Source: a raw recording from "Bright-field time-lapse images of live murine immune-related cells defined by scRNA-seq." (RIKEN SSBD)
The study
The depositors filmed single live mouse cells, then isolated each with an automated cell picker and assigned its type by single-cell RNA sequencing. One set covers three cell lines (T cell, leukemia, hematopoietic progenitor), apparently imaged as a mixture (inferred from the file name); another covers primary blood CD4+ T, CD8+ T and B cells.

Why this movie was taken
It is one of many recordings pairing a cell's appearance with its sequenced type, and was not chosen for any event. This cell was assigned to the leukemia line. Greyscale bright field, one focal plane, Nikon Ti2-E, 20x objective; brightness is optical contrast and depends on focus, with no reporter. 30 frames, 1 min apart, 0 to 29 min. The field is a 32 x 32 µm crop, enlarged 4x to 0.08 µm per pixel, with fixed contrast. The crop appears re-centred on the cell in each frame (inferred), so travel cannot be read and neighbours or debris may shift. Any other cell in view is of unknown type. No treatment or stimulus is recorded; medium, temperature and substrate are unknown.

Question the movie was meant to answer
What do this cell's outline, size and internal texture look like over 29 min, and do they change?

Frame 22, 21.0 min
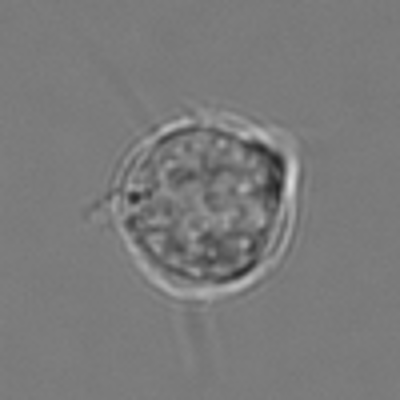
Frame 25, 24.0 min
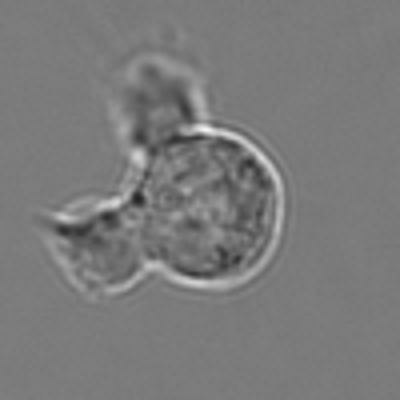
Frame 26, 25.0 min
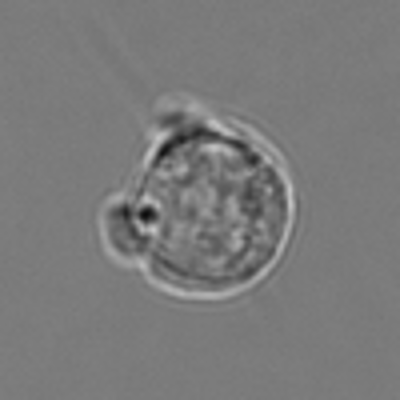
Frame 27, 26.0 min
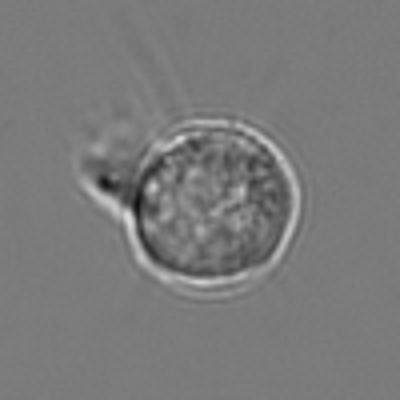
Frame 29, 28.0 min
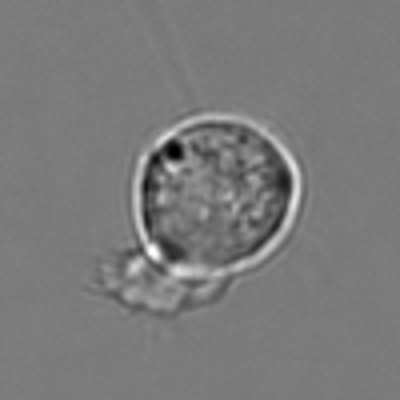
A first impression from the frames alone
The protruding sector travels round the rounded cell, resembling a slow circus movement. Seen: protrusions lie on one flank at 19-20 min, straddle the strand pole as two sites at 22-25 min, merge on the far side at 26 min, then shift to 27, 28 and 29 min sites, ending nearly opposite the strand. The active sector's middle moves in one rotational sense through roughly 200 degrees in about 10 min. The strand turns only about 20 degrees, and between 24 and 28 min the dark granule moves the opposite way, so rigid rotation of the whole cell does not explain it. Known: blebs can travel round the cortex of weakly attached rounded cells (circus movement). Inference: a travelling zone of cortical weakness or recovery, instead of random re-siting. The notes record local recurrence but not this ordered drift. Caveat: one sweep, with jumps between frames, so chance ordering is possible.

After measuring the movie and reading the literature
Protrusions shift around a leukemia cell once
Over ten minutes, the places where one rounded leukemia cell pushes out bulges shifted mostly one way around its edge, but the shift was jumpy, some spots were reused, it was seen in only one of six cells, and chance is not ruled out.

Whether this sweep is a true circus movement cannot be settled here. It was seen once, in 1 of 6 cells; the direction tests disagree and have little power; and the test of cause (1-5 s imaging with a labelled cortex) cannot be run on this record.

What is seen: a rounded mouse leukemia-line cell keeps pushing out bulges and spiky veils. I segmented the outline in every frame and measured protrusion at each angle. From frame 20 to 30 the active side moves from the right, over the upper and left margin, to lower left: a net 231 degrees counter-clockwise, or 248 relative to the strand, stable to segmentation settings. The strand turns about 20 degrees the other way and the dark granule also moves the other way late on, so crop drift does not explain it and rigid rotation is unlikely.

The movement is not smooth. In frames 23, 25 and 26 the 'middle' near 150 degrees is the average of two separate lobes, near 110 and 190 degrees, which recur. Averaging thus creates part of the apparent glide. A left stub is already present in frame 22 while the right edge still bulges. Only frames 27-30 advance in order, by three steps.

Does this need a preferred direction? Outline shape in this cell is remembered for a minute or two (correlation 0.45 against 0.08 shuffled, P=0.001), and such memory is found in 4 of 6 cells, not in the other two. Memory alone makes shuffled-frame tests too generous: P<0.005 here, but the same for a nearly stationary bulge in plate1_47. Keeping step sizes and randomising direction, the drift score gives P=0.23, also when scanned over the movie. Kymograph asymmetry gives P=0.14. Against my reading, the net sweep is nominally significant in most variants (P=0.023-0.047), another null gives P=0.029, and the strictest segmentation gives P=0.053. The window was chosen after seeing it, and the scan would detect a real drift of this speed only 58% of the time.

None of five other movies, three of them leukemia, shows a comparable sweep.

I favour protrusions re-sited with brief local memory and no set direction (about 70%), over circus movement (about 18%) or a swinging protrusive front (about 9%). The mechanism is inferred only. The nearest opened paper treats bleb sites in zebrafish progenitors as random cortical fluctuations (PMC4328143). Circus movement is known to me from memory; no open paper on it was retrieved. The record does not mention protrusions. What is left as new is at most one descriptive example.

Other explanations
1. True circus movement (travelling zone of cortical weakness), about 18%. For: net +231 deg, last lobes advance in one sense while strand and granule go the other way, nominal P values above. Against: two recurring lobes, a jump at frames 21-23, scanned test P=0.23, 1 of 6 cells. At 1 frame/min the rotation could also be aliased.
2. Re-polarising or a swinging protrusive front, about 9%. For: spiky, veil-like protrusions in frames 21, 23, 29 look more like ruffles than smooth blebs; extra faint fibres below the cell in frames 21-24. Not testable: re-centring removes travel.
3. Rigid rotation or rolling, about 2%. Against: strand and granule go the opposite way late on. Interior texture correlation was too weak to test it in most frame pairs, and tilt out of plane is not excluded with one focal plane.
4. Measurement or crop artefact, about 1%. Angles use each frame's own body circle, so translation cannot produce them; lobes are visible by eye and the sweep survives segmentation changes. However, averaging two lobes does create the smooth-looking intermediate angle in frames 23-26.

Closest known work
Nearest opened: PMC4328143 (keyword passages) treats blebbing in unpolarised zebrafish progenitors as random spatial fluctuations in cortical contractility. Same: bleb sites without a fixed direction. Differs: fish cells, switch to stable blebs, no ordered travel in the passages read.
PMC10778383 (opened, keyword passages): HT1080 cells bleb all round the perimeter or on one side according to vimentin distribution. Same: restricted blebbing sector. Differs: Arp2/3-inhibited cells, no ordered travel in the passages read.
PMC9337749 (opened, keyword passages): review of bleb positioning; no match for 'circus'.
PMC7028084 (opened, no keyword match): T-lymphocyte blebbing after partial Arp2/3 loss.
PMC4632591 (opened, keyword passages): bleb-retraction model; nothing on travelling sites there.
PMC8982894 (abstract only): periodic contraction waves travelling around mouse blastomeres; circulating cortical state, but contractions in embryos.
Circus movement itself is known to me from memory; no open paper on it was retrieved, so it is a lead, not a test. Left as new: at most one descriptive example in a sequenced mouse leukemia-line cell.

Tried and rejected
Interior-texture rotation: correlation too weak (peak c 0.10-0.36). Automatic granule tracking lost the granule in several frames; only clear frames used. Frame-shuffle P<0.005 rejected as sole evidence, since it also gave P<0.005 for the nearly stationary bulge in plate1_47. Frame-30 automatic angle 282 tested against the lobe angle 250: same conclusion. My earlier count of frame 24 as two recurring stubs was withdrawn: the north one lies at the strand base. Mean angles in near-smooth frames are noise, so whole-movie cumulative angles are not interpreted. plate3_39's memory is dominated by its knob; with the knob masked it was 0.34 against 0.19 shuffled, the latter computed with the knob, so not a clean test.

